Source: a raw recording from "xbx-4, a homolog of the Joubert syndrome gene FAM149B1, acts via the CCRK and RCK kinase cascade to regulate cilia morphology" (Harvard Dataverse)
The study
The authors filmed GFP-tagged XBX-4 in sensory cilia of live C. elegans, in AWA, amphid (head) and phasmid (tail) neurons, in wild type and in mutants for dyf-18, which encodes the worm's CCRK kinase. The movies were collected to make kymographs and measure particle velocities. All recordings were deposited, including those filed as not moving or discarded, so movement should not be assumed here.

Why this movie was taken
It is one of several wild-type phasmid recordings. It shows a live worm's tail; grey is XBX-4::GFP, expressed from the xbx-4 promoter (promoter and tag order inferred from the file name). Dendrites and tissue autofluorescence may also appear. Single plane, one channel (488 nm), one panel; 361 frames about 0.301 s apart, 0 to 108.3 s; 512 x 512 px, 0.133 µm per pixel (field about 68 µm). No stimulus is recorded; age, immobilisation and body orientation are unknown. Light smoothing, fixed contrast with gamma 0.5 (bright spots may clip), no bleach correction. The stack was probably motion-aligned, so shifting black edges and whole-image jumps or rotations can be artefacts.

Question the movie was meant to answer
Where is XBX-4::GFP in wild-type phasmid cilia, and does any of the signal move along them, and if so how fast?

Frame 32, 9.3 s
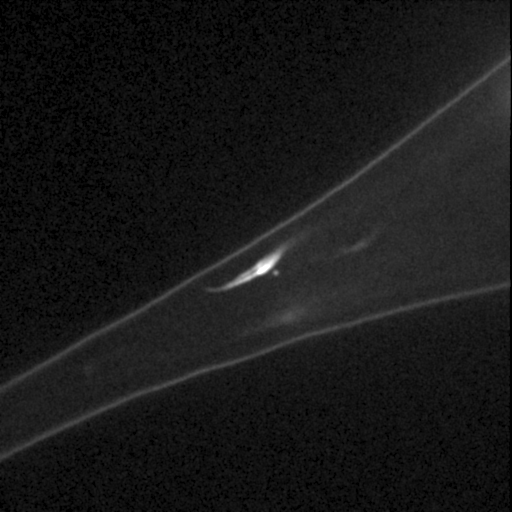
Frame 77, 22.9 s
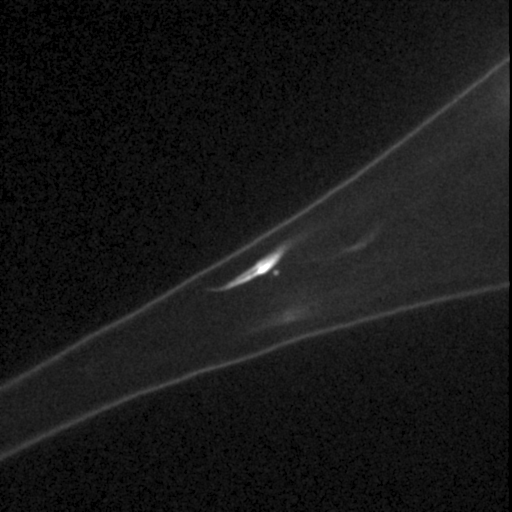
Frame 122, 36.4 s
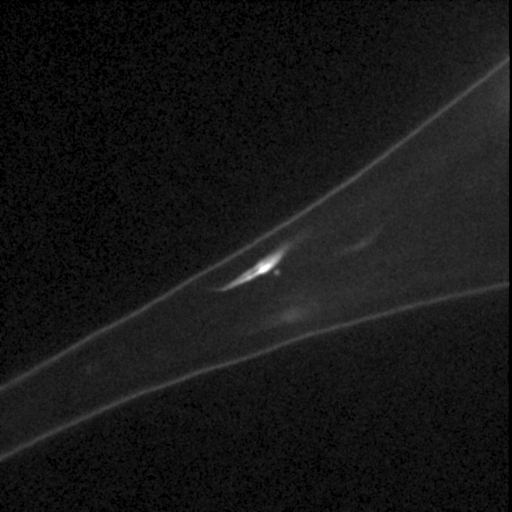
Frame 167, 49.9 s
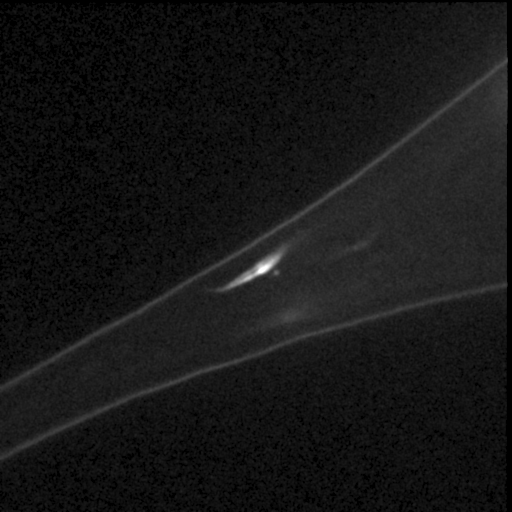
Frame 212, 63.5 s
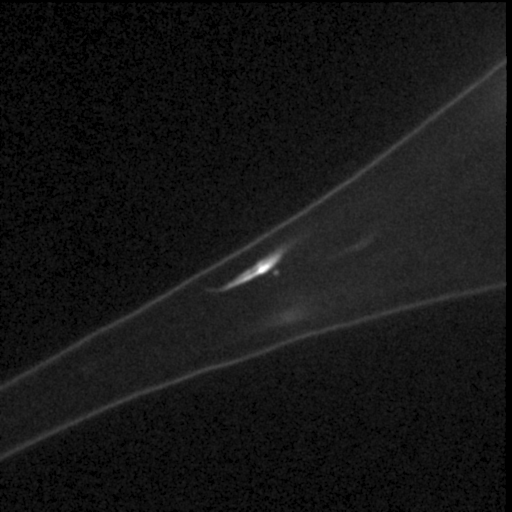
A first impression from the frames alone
A small fraction of XBX-4 travels tipward in trains, slowly near the base and faster beyond it. The notes report faint patches, 5–10% above local signal, drifting tipward at about 0.4–0.5 µm/s near the base and 0.7–0.8 µm/s in the middle, in several separate intervals (about 4–9, 22–26, 54–60 and 82–99 s). The contact sheets are too coarse in time to show individual patches, so this rests on the frame-by-frame notes. Anterograde IFT in C. elegans cilia runs in this range and is slow across the transition zone. The inference is that XBX-4 rides or belongs to anterograde trains and follows the same change in speed. Kinesin-II handing over to OSM-3, crowding in the transition zone, or a foreshortened path near the base could each give the slower start. A FAM149B1 homolog travelling as IFT cargo would place it where it could meet ciliary kinases along the whole axoneme.

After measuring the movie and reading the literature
Cilium protein speeds up after leaving the base
In the tail sensory cilia of four worms, faint patches of the Joubert-syndrome-related protein XBX-4 move toward the tip, and in three of the four they are slower in the first micrometre (about 0.4-0.5 micrometres per second) than further out (about 0.6 or more), as known ciliary transport is.

XBX-4 is the worm relative of FAM149B1, a Joubert syndrome protein, and regulates the ciliary kinase DYF-18/CCRK. The first reader saw faint XBX-4::GFP patches moving tipward in a wild-type phasmid bundle, slower near the base. What carries them and what slows them cannot be tested here: there is no IFT co-label, transition-zone marker or motor mutant.

The motion is real. Near the base the tipward signal stands 17-30 standard deviations above frame-shuffled movies, baseward 3-5. Strips along the cuticle and beside the cilium show no direction, yet reveal injected patches. Tipward excess is found in 5 of 6 wild-type strands, in 4 of 4 worms, though weakly in wt231. Patches are about 5-7% of local brightness and run almost throughout the movie.

The change in speed is real in this worm: 0.36-0.38 µm/s within about 1 µm of the base, 0.63 µm/s at 2.6-3.8 µm, with separated intervals. It survives redrawn paths, other strip widths, other detrending and uncorrected gamma in all 16 runs, and constant-speed simulations stay flat. The two strands nearly merge beyond 3 µm, so they are not independent there. Overall, 4 of 6 strands in 3 of 4 worms show the rise. wt231 (0.56 to 0.63) and wt203 upper do not, and wt224's top value of 0.99 rests on weak signal.

The meaning is inference. The slow stretch lies around a dip in XBX-4 brightness just beyond the base, a plausible transition zone. Published single-molecule work in these cilia finds IFT components slow there, about 350 nm/s at its end, then accelerating beyond about 1 µm, ascribed to crowding and progressive motor engagement (PMC11043347). The simplest reading is that some XBX-4 rides anterograde trains. Here the rise continues to about 3 µm, so motor handover may contribute. A tilted path near the base is not excluded: the lower strand stays narrow at its base, against a steep tilt, but the upper strand is somewhat broader there.

In dyf-18, 0 of 3 endings in 2 worms show tipward excess. Patches of wild-type strength would have been detected, but in one of the two worms motion as weak as in the faintest wild-type strands would not. This is a lead, not a result.

Novelty is modest. The deposit states that the authors measured XBX-4::GFP movement and velocities in these cilia and genotypes; the paper could not be opened. What may remain new is the position-resolved speed, a new case of known IFT behaviour. Decisive tests are co-imaging with an IFT-B protein and a transition-zone marker, and the same profile in kinesin-II, osm-3 and transition-zone mutants.

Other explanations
1. Alignment, projection or averaging artefact. Single plane, so no projection. Jitter shifts all positions in phase and has no direction; off-cilium ratios are 0.99; registered and unregistered agree; path, width, detrending and gamma do not matter. The movies were smoothed by 0.8 px, which cannot create direction. About 0.01.
2. Foreshortening: a steep tilt near the base at constant true speed. Would need roughly 54 degrees (0.37/0.63; inference). Partial test: the lower strand's half-width is no larger at the base (0.24-0.38 µm at 0.4-0.8 µm) than at 3.4 µm (0.33-0.35), against a steep tilt; but the upper strand's outer flank narrows from 0.54 to about 0.25 µm, which allows some defocus there. Neighbouring strands blur this test. The ramp also appears in two worms lying at other angles. About 0.12 as main cause.
3. Kinesin-II to OSM-3 handover (established two-motor scheme). Same speed range; not testable here; the rise continuing to about 3 µm favours a contribution. About 0.3 as main cause.
4. Flicker or falling brightness biasing speed. Flat constant-speed simulations; an analysis without local common-mode removal gave spurious 2 µm/s peaks and was rejected. About 0.03.
5. Diffusion: would be symmetric; ratios reach 2.8.

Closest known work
Nearest opened: PMC11043347 (passages read): single-molecule kinesin-II, OSM-3, IFT dynein and tubulin entering C. elegans phasmid cilia. Same: cilia type, slow transition zone, acceleration after about 1 µm, ascribed to crowding and progressive motor engagement. Differs: not XBX-4; single molecules rather than bulk patches. What is left as new: only that XBX-4 follows such a speed profile, unless the unread source paper shows it.
PMC8692433 (source; could not be opened): XBX-4::GFP kymographs and velocities, known only through the record.
PMC13126320 (passages read): xbx-4 mutant behaviour; no transport data in the passages found.
PMC9391949 (passages read): XBX-4 regulates DYF-18; no XBX-4 motion in the passages found.
PMC3555793 (read): MAK/MRK/MOK and IFT speed in mammalian cells; not XBX-4.
PMC3555962 (abstract opening only): kinesin-II and OSM-3 together in the middle segment, OSM-3 alone and faster distally, amphid cilia.
Prevo et al. 2015 and Oswald et al. 2018, cited within PMC11043347 for slow transition-zone IFT; not opened.

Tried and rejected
Speed profile without local common-mode subtraction: flicker gave meaningless 2 µm/s peaks. Peak-lag time of flight: too noisy for numbers in upper, wt224 and wt231; used as a picture only for lower and wt203 lower. Bursts at the reader's four intervals: motion is near-continuous. Treating the two strands as independent mid-cilium replicates: withdrawn, correlated 0.57-0.92 from 3 µm on. Retrograde motion: baseward z of 5-8 beyond 3-4 µm, but the ratio is near 1 and noise is symmetric, so no claim. wt203 upper: no tipward excess in the band test and no ramp. wt224 frames before 50 and wt203 frames before 72 dropped for brightness jumps. dyf-18_183 has misshapen endings and about 3 µm of usable cilium. In dyf-18 no excess appears in slower (0.15-0.3) or faster (0.8-1.5 µm/s) bands either.

